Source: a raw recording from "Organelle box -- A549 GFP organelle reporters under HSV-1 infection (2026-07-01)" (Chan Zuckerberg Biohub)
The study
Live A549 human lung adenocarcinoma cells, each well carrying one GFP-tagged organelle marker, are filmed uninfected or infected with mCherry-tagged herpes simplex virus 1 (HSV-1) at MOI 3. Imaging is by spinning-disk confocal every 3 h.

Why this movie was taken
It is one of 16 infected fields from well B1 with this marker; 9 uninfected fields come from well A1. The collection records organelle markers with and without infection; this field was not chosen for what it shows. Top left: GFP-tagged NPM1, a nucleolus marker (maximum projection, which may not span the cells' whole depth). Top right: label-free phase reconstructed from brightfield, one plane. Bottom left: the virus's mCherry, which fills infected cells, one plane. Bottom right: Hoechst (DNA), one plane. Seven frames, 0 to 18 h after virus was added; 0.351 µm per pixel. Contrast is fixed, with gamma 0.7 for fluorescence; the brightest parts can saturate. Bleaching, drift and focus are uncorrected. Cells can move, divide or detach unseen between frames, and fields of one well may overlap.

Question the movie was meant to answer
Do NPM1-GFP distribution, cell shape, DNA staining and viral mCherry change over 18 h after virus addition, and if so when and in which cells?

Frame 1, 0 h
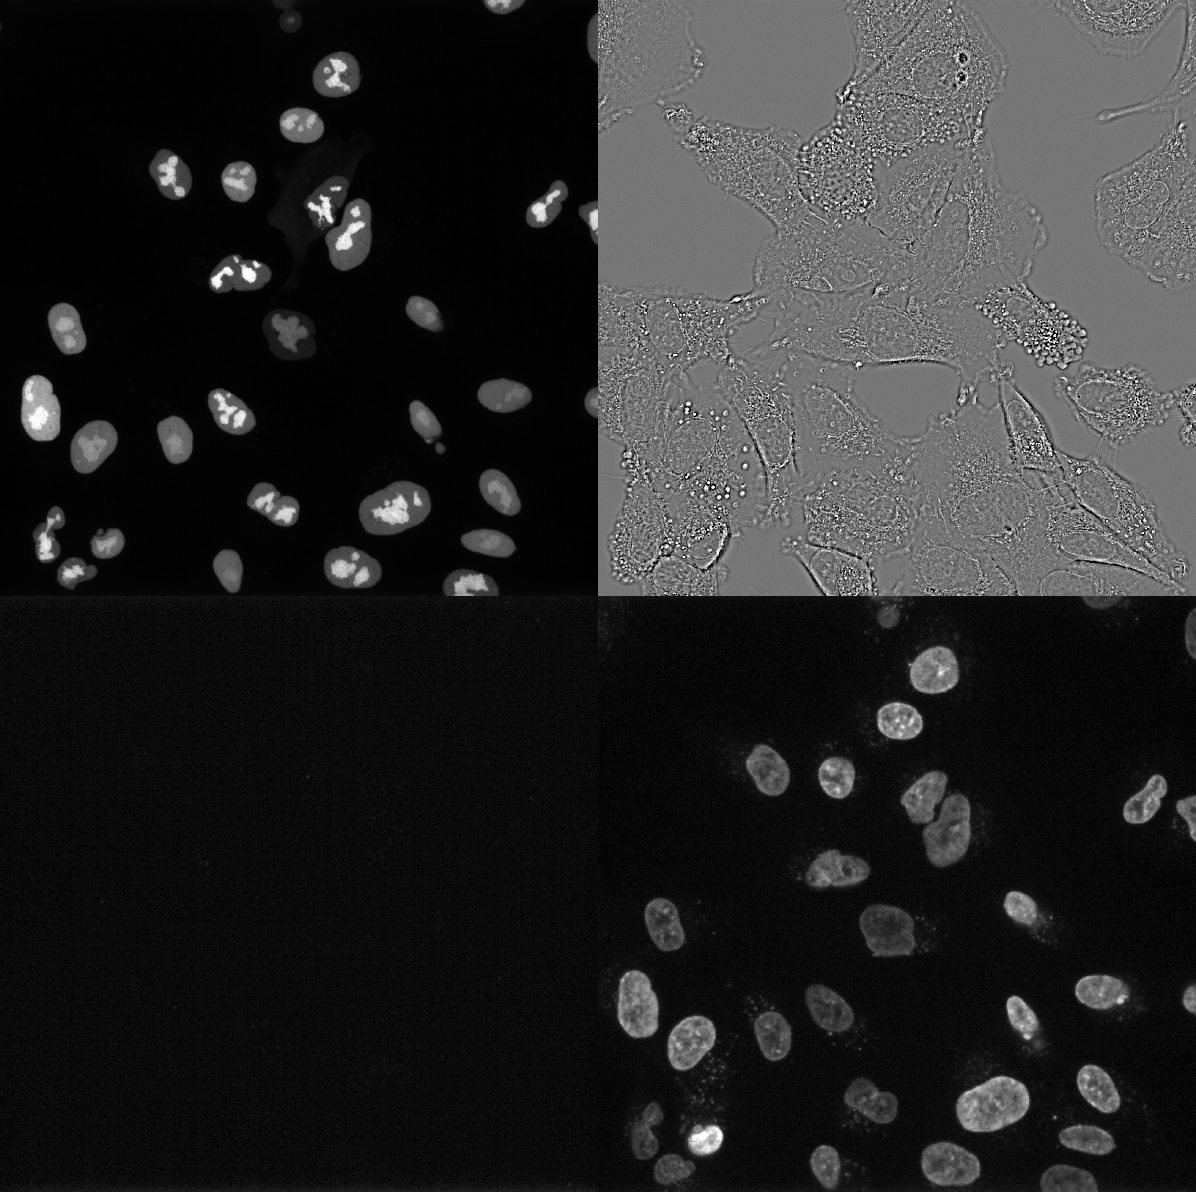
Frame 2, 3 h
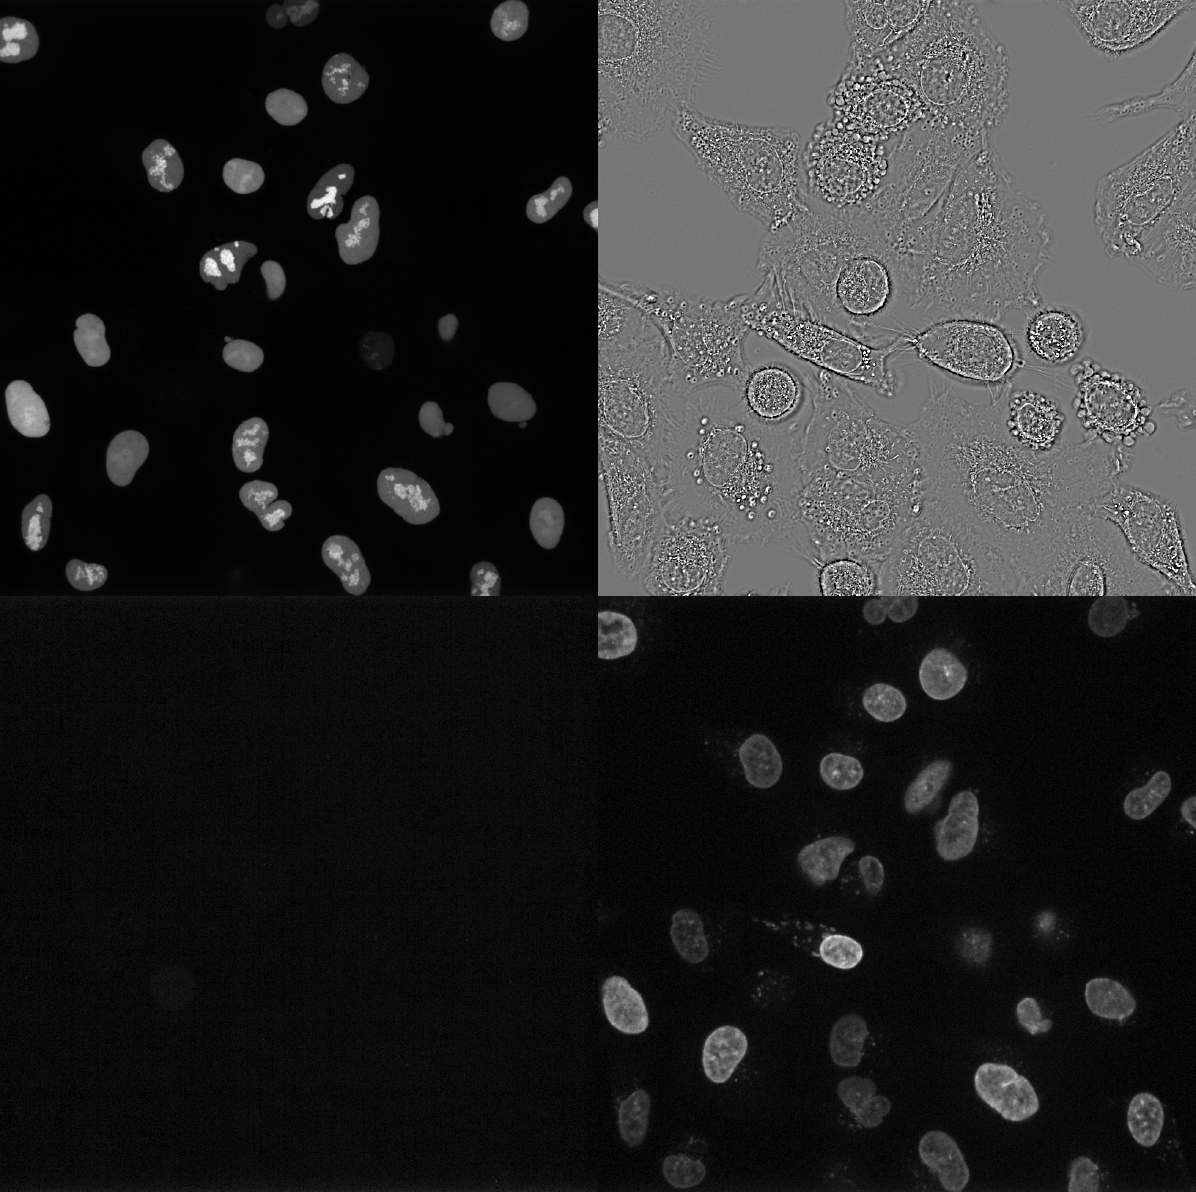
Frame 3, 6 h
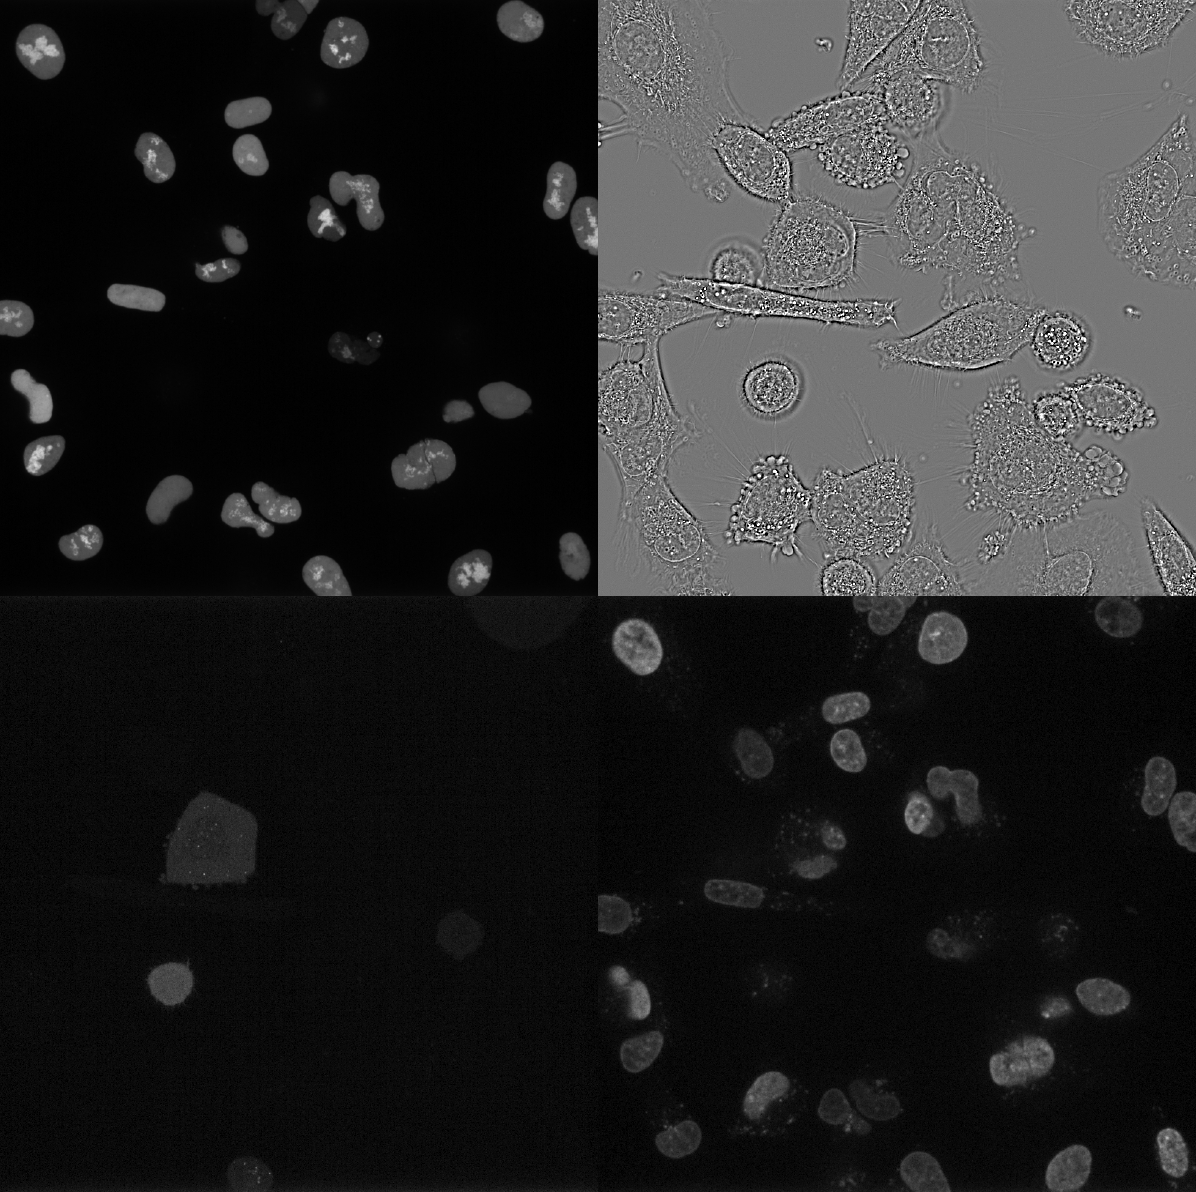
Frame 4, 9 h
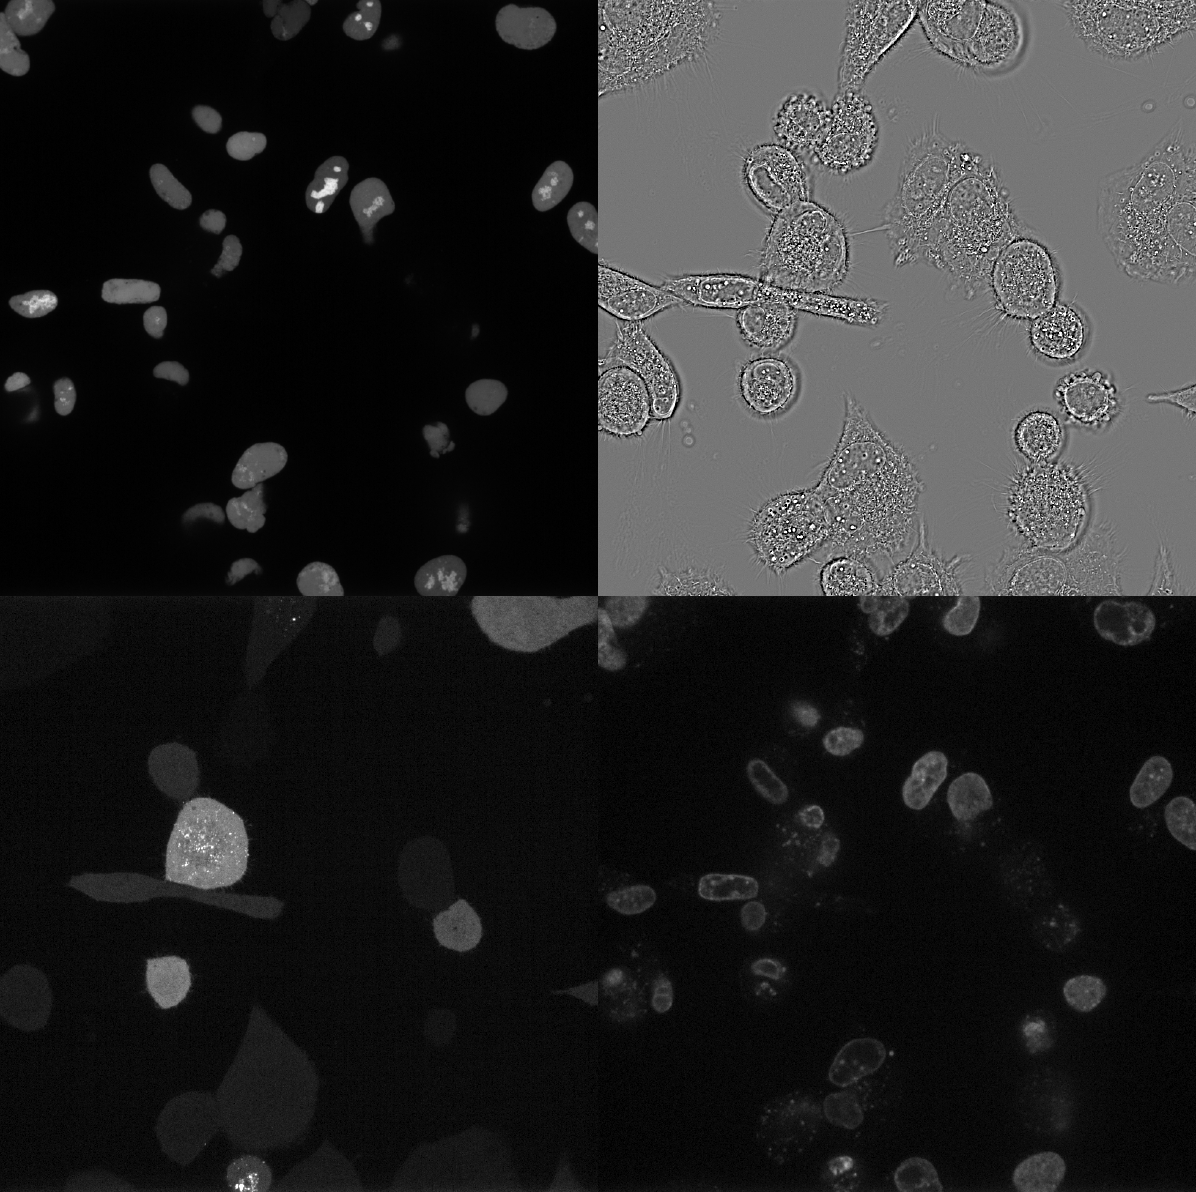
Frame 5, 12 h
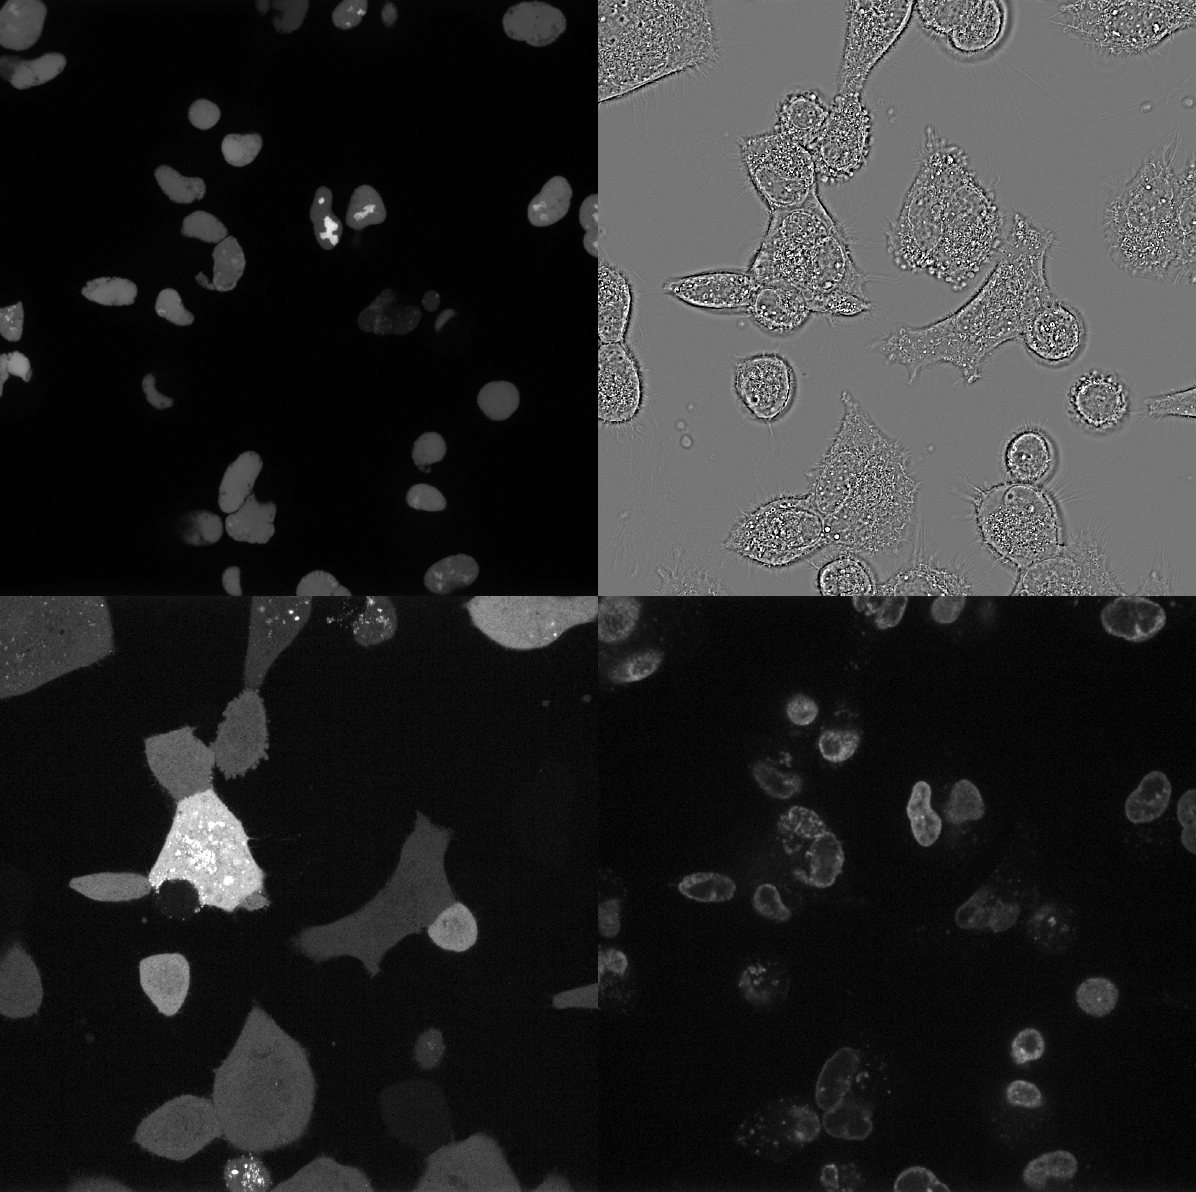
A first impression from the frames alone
Nucleolar NPM1 falls by 3 h, before reporter or chromatin margination. Seen: 16 of 19 trackable nuclei lost NPM1 contrast between 0 and 3 h, against 2 of 43 in three uninfected fields, with mCherry at background and no Hoechst rims. Established: UL24 can redistribute NPM1, and HSV-1 replication reorganises nuclei. Inference: so early a response in so many cells suggests an incoming tegument or immediate-early effect, a stress response or an inoculum component, and not displacement by replication compartments. The controls share one other well.

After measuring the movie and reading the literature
Nucleoli lose NPM1 early in herpes-infected well
In one well given herpes simplex virus, 53 of 68 followed nuclei lost over 30% of their nucleolar NPM1 contrast within three hours, usually before the viral reporter was visible, against 1 of 38 in one uninfected well.

The decisive tests are missing: no mock inoculum, inactivated virus, inhibitor, UL24 mutant, second nucleolar marker or replicate well. What follows establishes an early change in one infected well, not its cause.

The nucleolar change is real. At 0 h NPM1-GFP mostly fills solid nucleoli. By 3 h many are lacy, and nuclei that began with weak nucleolar contrast are often nearly uniform. In the main field 15 of 18 paired nuclei lost more than 30% of their contrast; over four fields of that well, 53 of 68 did, against 1 of 38 in two fields of one uninfected well. Contrast keeps falling to about 1.2 by 15-18 h, while an uninfected field stays above 4.

Could imaging produce it? GFP is a maximum projection that may miss part of the cell, and cells round up. Yet among nuclei with steady area and nucleoplasmic signal, 25 of 29 still lost over 30%, against 1 of 24 uninfected. Blur would smooth nucleoli, whereas they become more broken. The projection does prevent mass accounting: in main, nucleoplasm barely brightened and total projected signal fell about 15%, so movement into the nucleoplasm is not shown.

Timing relative to the reporter needs one correction: one rounded cell already carries faint mCherry at 3 h and another is marginal. Clear Hoechst rims appear by 9 h in main, not 3 h.

Infection is favoured over handling, at about 75%. At 9 h strong nucleoli persist in 11 of 37 mCherry-negative and 2 of 50 positive nuclei, although one field, B_1_1, runs the other way (0/8 and 2/17). Within fields, greater loss at 3 h goes with more mCherry at 12 h (-0.51, n=36). But a simple split is not significant: 23 of 27 early losers and 5 of 9 retainers became positive (p=0.09). Four early losers stayed negative, and one retainer became among the brightest. One nucleus kept its nucleoli and stayed mCherry-negative to 18 h, an n of one.

The nearest paper opened reports that HSV-1 redistributes B23/NPM1, with UL24 involved and sufficient. Later authors call UL24 late, and one UL24 study examined 9 and 18 h. Tegument US11 binds NPM1 in vitro, but nothing here tests it. Three-hour sampling cannot separate tegument, immediate-early and early products. The 2011 B23 paper was not opened and may show early times. What may be new is only the live single-cell timing.

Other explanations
1. Inoculum, medium-change or well effect. For: nearly all nuclei respond, one well each, no mock; 4/27 early losers stayed mCherry-negative to 12 h. Against: continued progression, not recovery; within-field link to later mCherry; one nucleus keeping its nucleoli in the same medium. About 20%. Untested by mock.
2. Bleaching, focus or display. Against: uninfected fields with the same spacing and contrast are stable; texture becomes finer, opposite to blur; saturation at 0 h would hide loss, not create it. Under 3%.
3. Cell rounding or the maximum projection. For: rounding is visible at 3 h. Against: 25/29 shape-steady nuclei still lost >30%, against 1/24. About 4%.
4. UL24 dispersal as published (a version of the infection explanation). For: UL24 relocalises B23 and suffices alone. Against by timing only: called late. About 20-25% as main cause at 3 h; more likely at 6-12 h.
5. Host shutoff or nucleolar stress from reduced rRNA or GFP synthesis (also within infection). For: total projected GFP falls and nucleoplasm barely rises. Against: does not by itself explain lacy texture. Untested.

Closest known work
Nearest: PMC3019417 (opened). HSV-1 redistributes B23/NPM1, with UL24 involved and sufficient alone; same virus and protein. Differs: meeting abstract, no time course, no live reporter comparison.
PMC9412354 (opened in passages): KSHV makes NPM1 diffuse or marginal; reviews near-complete nucleolar destruction by HSV-1 and attributes NPM1/nucleolin redistribution to late UL24.
PMC10535440 (opened in passages): UL24 and nucleolin; infected cells fixed at 9 and 18 h; no 3 h NPM1 data in passages read.
PMC4704560 (opened in passages): tegument protein US11 binds NPM1 in vitro; no infection timing.
PMC5722503 (opened in passages): Pol I inhibition reduces HSV-1 early transcripts; no NPM1 relocation.
Cited there but not opened: Lymberopoulos 2011 (UL24 and B23), Lymberopoulos and Pearson 2007 and 2010, Calle 2008. These may contain early times.
Left as possibly new: only the live single-cell timing, partial NPM1 loss by 3 h before most cells show the reporter.

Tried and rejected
Defocus: blur moved texture the wrong way. Bleaching: controls stable. Rounding/projection: effect persists in shape-steady nuclei. Baseline contrast as forecast of later mCherry: none (rho -0.07 and -0.02). Removing two implausible matches (ratios 5.3 and 2.9) left within-field forecasts of -0.33 (p=0.025) and -0.51 (p=0.002), but yes/no splits stayed non-significant (p=0.23, 0.13). Weak-baseline nuclei losing more: 0.37 against 0.56 and p=0.003 on looser matching, but B_1_1 disagreed, so suggestive only; no stable correlation with baseline in two of four fields. Persistence of the nucleolar body without NPM1: phase and Hoechst too ambiguous. Hoechst dimming at 3 h also occurs in controls (0.77-0.81), so unused. The texture rise was small in B_1_15 (1.07). Unpaired nuclei (24 of 97 at 0 h are not comparable case by case: 29 of 97 infected and 5 of 43 uninfected unpaired) could bias pairs, though population medians agree. I used two uninfected fields, not the first reader's three. Last two searches were refused, so absence in print is weakly tested.

